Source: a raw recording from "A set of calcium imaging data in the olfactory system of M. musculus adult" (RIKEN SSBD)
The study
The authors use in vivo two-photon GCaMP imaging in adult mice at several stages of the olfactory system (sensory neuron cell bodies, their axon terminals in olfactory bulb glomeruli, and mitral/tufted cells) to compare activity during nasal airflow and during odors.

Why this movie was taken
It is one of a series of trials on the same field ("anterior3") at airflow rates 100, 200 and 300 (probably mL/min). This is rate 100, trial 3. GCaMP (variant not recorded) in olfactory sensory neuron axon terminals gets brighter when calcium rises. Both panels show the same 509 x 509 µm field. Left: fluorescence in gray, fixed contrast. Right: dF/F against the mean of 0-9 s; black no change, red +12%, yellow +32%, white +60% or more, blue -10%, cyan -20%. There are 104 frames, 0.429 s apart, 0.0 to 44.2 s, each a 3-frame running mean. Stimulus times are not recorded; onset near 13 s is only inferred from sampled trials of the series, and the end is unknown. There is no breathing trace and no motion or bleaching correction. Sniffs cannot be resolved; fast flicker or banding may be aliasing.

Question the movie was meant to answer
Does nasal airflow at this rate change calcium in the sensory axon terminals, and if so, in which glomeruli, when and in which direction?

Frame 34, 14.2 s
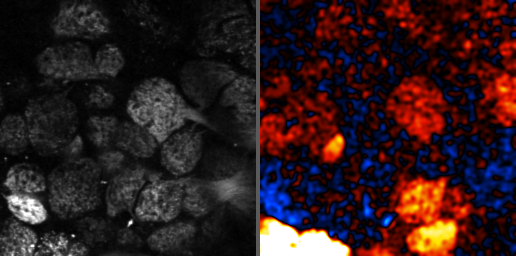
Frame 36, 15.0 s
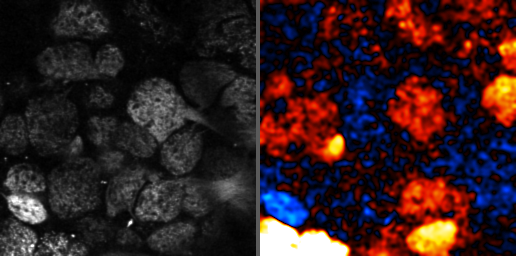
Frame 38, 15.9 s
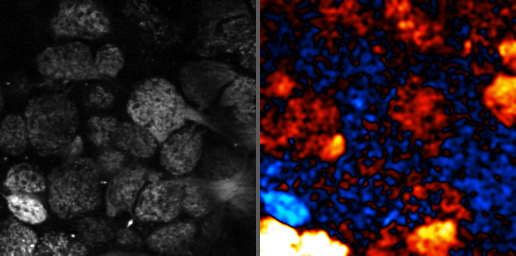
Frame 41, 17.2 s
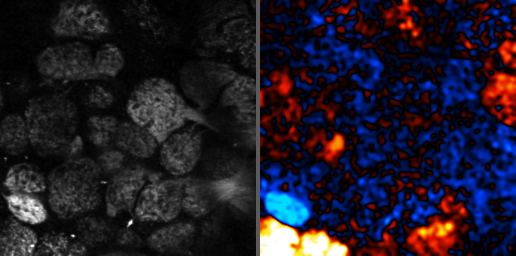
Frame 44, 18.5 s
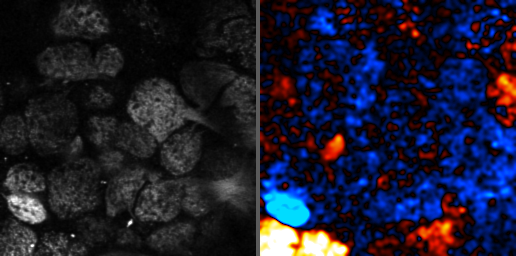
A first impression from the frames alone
The brightest sensory glomerulus loses calcium signal for about ten seconds while its neighbours are excited. Seen: loss fills the outline by 15.0 s, reaches the bottom of the dF/F scale by about 18 s, keeps deepening to about 27% below rest near 23.6 s, turns upward at about 24.0 s as the excited terminals empty, and is near reference inside by 32.6 s. Background: presynaptic inhibition of these terminals has mostly been described as intraglomerular, so an unexcited glomerulus silenced beside excited ones would be unusual. Inference: its axons may be tonically active and either silenced in the nose (flow-suppressed firing, or removal of an ambient ligand by the air stream) or inhibited in the bulb. The notes report that the loss recurs and grows with flow rate, which argues against chance movement.

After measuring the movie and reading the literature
One smell-nerve cluster dims as nasal airflow rises
In six of six recordings of one spot in a mouse's smell centre, the brightest cluster of smell-nerve endings dimmed by about a quarter, and by about two fifths at the strongest flow, during the seconds when nasal airflow lit up other clusters, then recovered; the cause is untested.

What caused this dimming is untested: these files hold no trial without air, no calcium-independent label, no drug block and no cell-body recording of the same receptor type.

What is seen is firm. Sensory neurons sharing a receptor send axons to common glomeruli. In this field air excites many; the brightest goes the other way. It starts to fall at about 13 s, reaches -28% at 22-24 s, turns at 24 s as the excited terminals decline, and is at rest by about 33 s, against a baseline SD near 1%. The loss fills the outline, preserves texture and occurs with almost no drift. It recurs in six of six movies: three at rate 100 reach -28%, one at 200 reaches -35%, two at 300 reach -41 and -43%. In the three higher-rate movies the adjoining glomerulus brightens by 14-20%, against a general focus or blood effect; in two of three rate-100 movies it dims by 8-9%. No other site in the field is comparably and consistently suppressed. All this is one glomerulus in one field, presumably one animal, with few trials per rate.

Why it falls is less certain. High resting brightness that can drop by two fifths suggests axons with raised resting calcium, but this is inference. Inhibition by excited neighbours is weakened by the lack of any gradient towards them, and by the whole-field excitation rising several-fold while the loss rises at most about 1.6-fold. The loss also grows from 200 to 300 while the two neighbours do not. Against my reading, a saturating drive from one neighbour describes all six movies with one gain, better than a step of fixed size, and nothing separates it clearly from a flow-dependent step. I lean to suppression in the nose (about 58%) over bulbar inhibition (about 37%). Within the nose, flow itself, washout of an ambient odorant and an inhibitory trace in the air cannot be separated.

The running mean and dF/F display could not produce this; absolute percentages depend on an unknown black level.

The record carries no paper. The probable source, Iwata et al. 2017, was not found in the open collection, so whether its Fig. 1D shows this is unknown. The nearest paper opened finds mouse lateral-bulb sensory glomeruli that respond negatively to positive pressure change, with mild suppression dorsally. In honey bees clean air strongly inhibits some glomeruli. Air-evoked decreases are thus a known kind of response; what I did not find in print is a sharply bounded loss of this size, larger at higher flow, in one mouse sensory glomerulus.

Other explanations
1. Presynaptic inhibition in the bulb, from neighbours (GABA-B or D2), about 37%. For: closest neighbours are the strongest responders, same on/off times, and a saturating drive from one of them describes all six movies with one gain (rms 0.031). Against: no gradient, the other adjoining glomerulus is excited at 200-300, whole-field drive and the other neighbour fit poorly, loss still grows from 200 to 300. PMC7335155 states that GABA-B reduction of OSN responses is largely intraglomerular. A glomerulus with high resting calcium may simply be the only one where such inhibition shows.
2. Focus or lateral motion, about 2%. For: the other five movies drift by 0.25-0.55 px. Against: the main movie barely moves; texture kept; dose order consistent.
3. Haemodynamic absorption or pH, about 3%. For: slow; mild field-wide dimming in 2 of 3 rate-100 movies. Against: sharply bounded, up to -43% while neighbours rise. A glomerulus-specific pH change is not excluded.
4. Bleaching or display processing, below 1%: full recovery; seen in linearised gray as well as dF/F.
5. Within the nasal account, flow suppression itself, ambient-ligand washout and an inverse-agonist contaminant cannot be told apart.

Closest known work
PMC6768483 (opened; nearest): OMP-GCaMP6f sensory input in mouse dorsal and lateral bulb. Ventral-lateral glomeruli respond positively to negative pressure change and negatively to positive pressure change; dorsal bulb shows mild response suppression. Same: mouse OSN terminals, clean air or pressure, decreases. Differs: external flow/vacuum in freely breathing mice, z-scored population responses attributed to differential pressure. What is left as new, in the passages read: one sharply bounded glomerulus losing 28-43% of resting fluorescence, more at higher flow, beside excited ones.
PMC8691435 (opened): honey bee antennal lobe; clean air excites some glomeruli and strongly inhibits others, inhibition not significantly larger at higher flow; authors suggest local neurons. This is a precedent for the rival bulbar reading.
PMC7335155 (opened): mouse OSN terminals; inhibitory responses easier to detect in glomeruli than in cell bodies; odours, not air.
Inagaki et al. 2020 Cell Reports and Xu et al. 2020 Science (not opened; PMC7443284 unavailable): titles/citations indicate odour-evoked inhibition of OSNs; leads only.
PMC6597857 (opened): mitral and tufted cells suppressed by clean-air inhalation; downstream cells.
PMC12506969, PMC7378796 (opened in part): airflow discrimination, sniff locking; no such terminal fall in the passages read.
Wu et al. 2017 (PMC6596515) and Connelly et al. 2015 (PMC4299258): not in the open collection.

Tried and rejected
Motion or focus: rejected for the main movie. Display clipping (10-19% of interior pixels) removed, does not create the effect. Bleaching, repeated frames: rejected.
Could the processing have produced it? The 3-frame running mean smears timing by about 0.4 s but cannot make a 19 s fall. The dF/F panel does not subtract the detector offset, which would shrink rather than invert a change. The black level of the gray panel is unknown, so absolute percentages are approximate. Times between movies are not aligned to a recorded stimulus.
Against or uninformative: the saturating-neighbour fit favours the rival over a fixed step. In single-movie fits the second neighbour beat a step in one movie and the slow neighbour was worse in all six. Upper glomerulus also fell in 2 of 3 rate-100 movies. Small bright specks as a calcium-independent reference: one does not fall but is noisy, others sit in responding tissue; weak. Spontaneous-fluctuation test of tonic activity: baseline correlations inconsistent (-0.19 to 0.83), so tonic activity is unsupported by direct measurement. Other suppressed tiles: at rate 300 the lowest outside the glomerulus are -9 to -13%, one at its margin, one at the right edge; a dim right-edge tile reaches -20 to -23% in 2 of 3 rate-100 movies and is not among the lowest at higher flow, not claimed. Movie 200_4 not opened (limit of five).

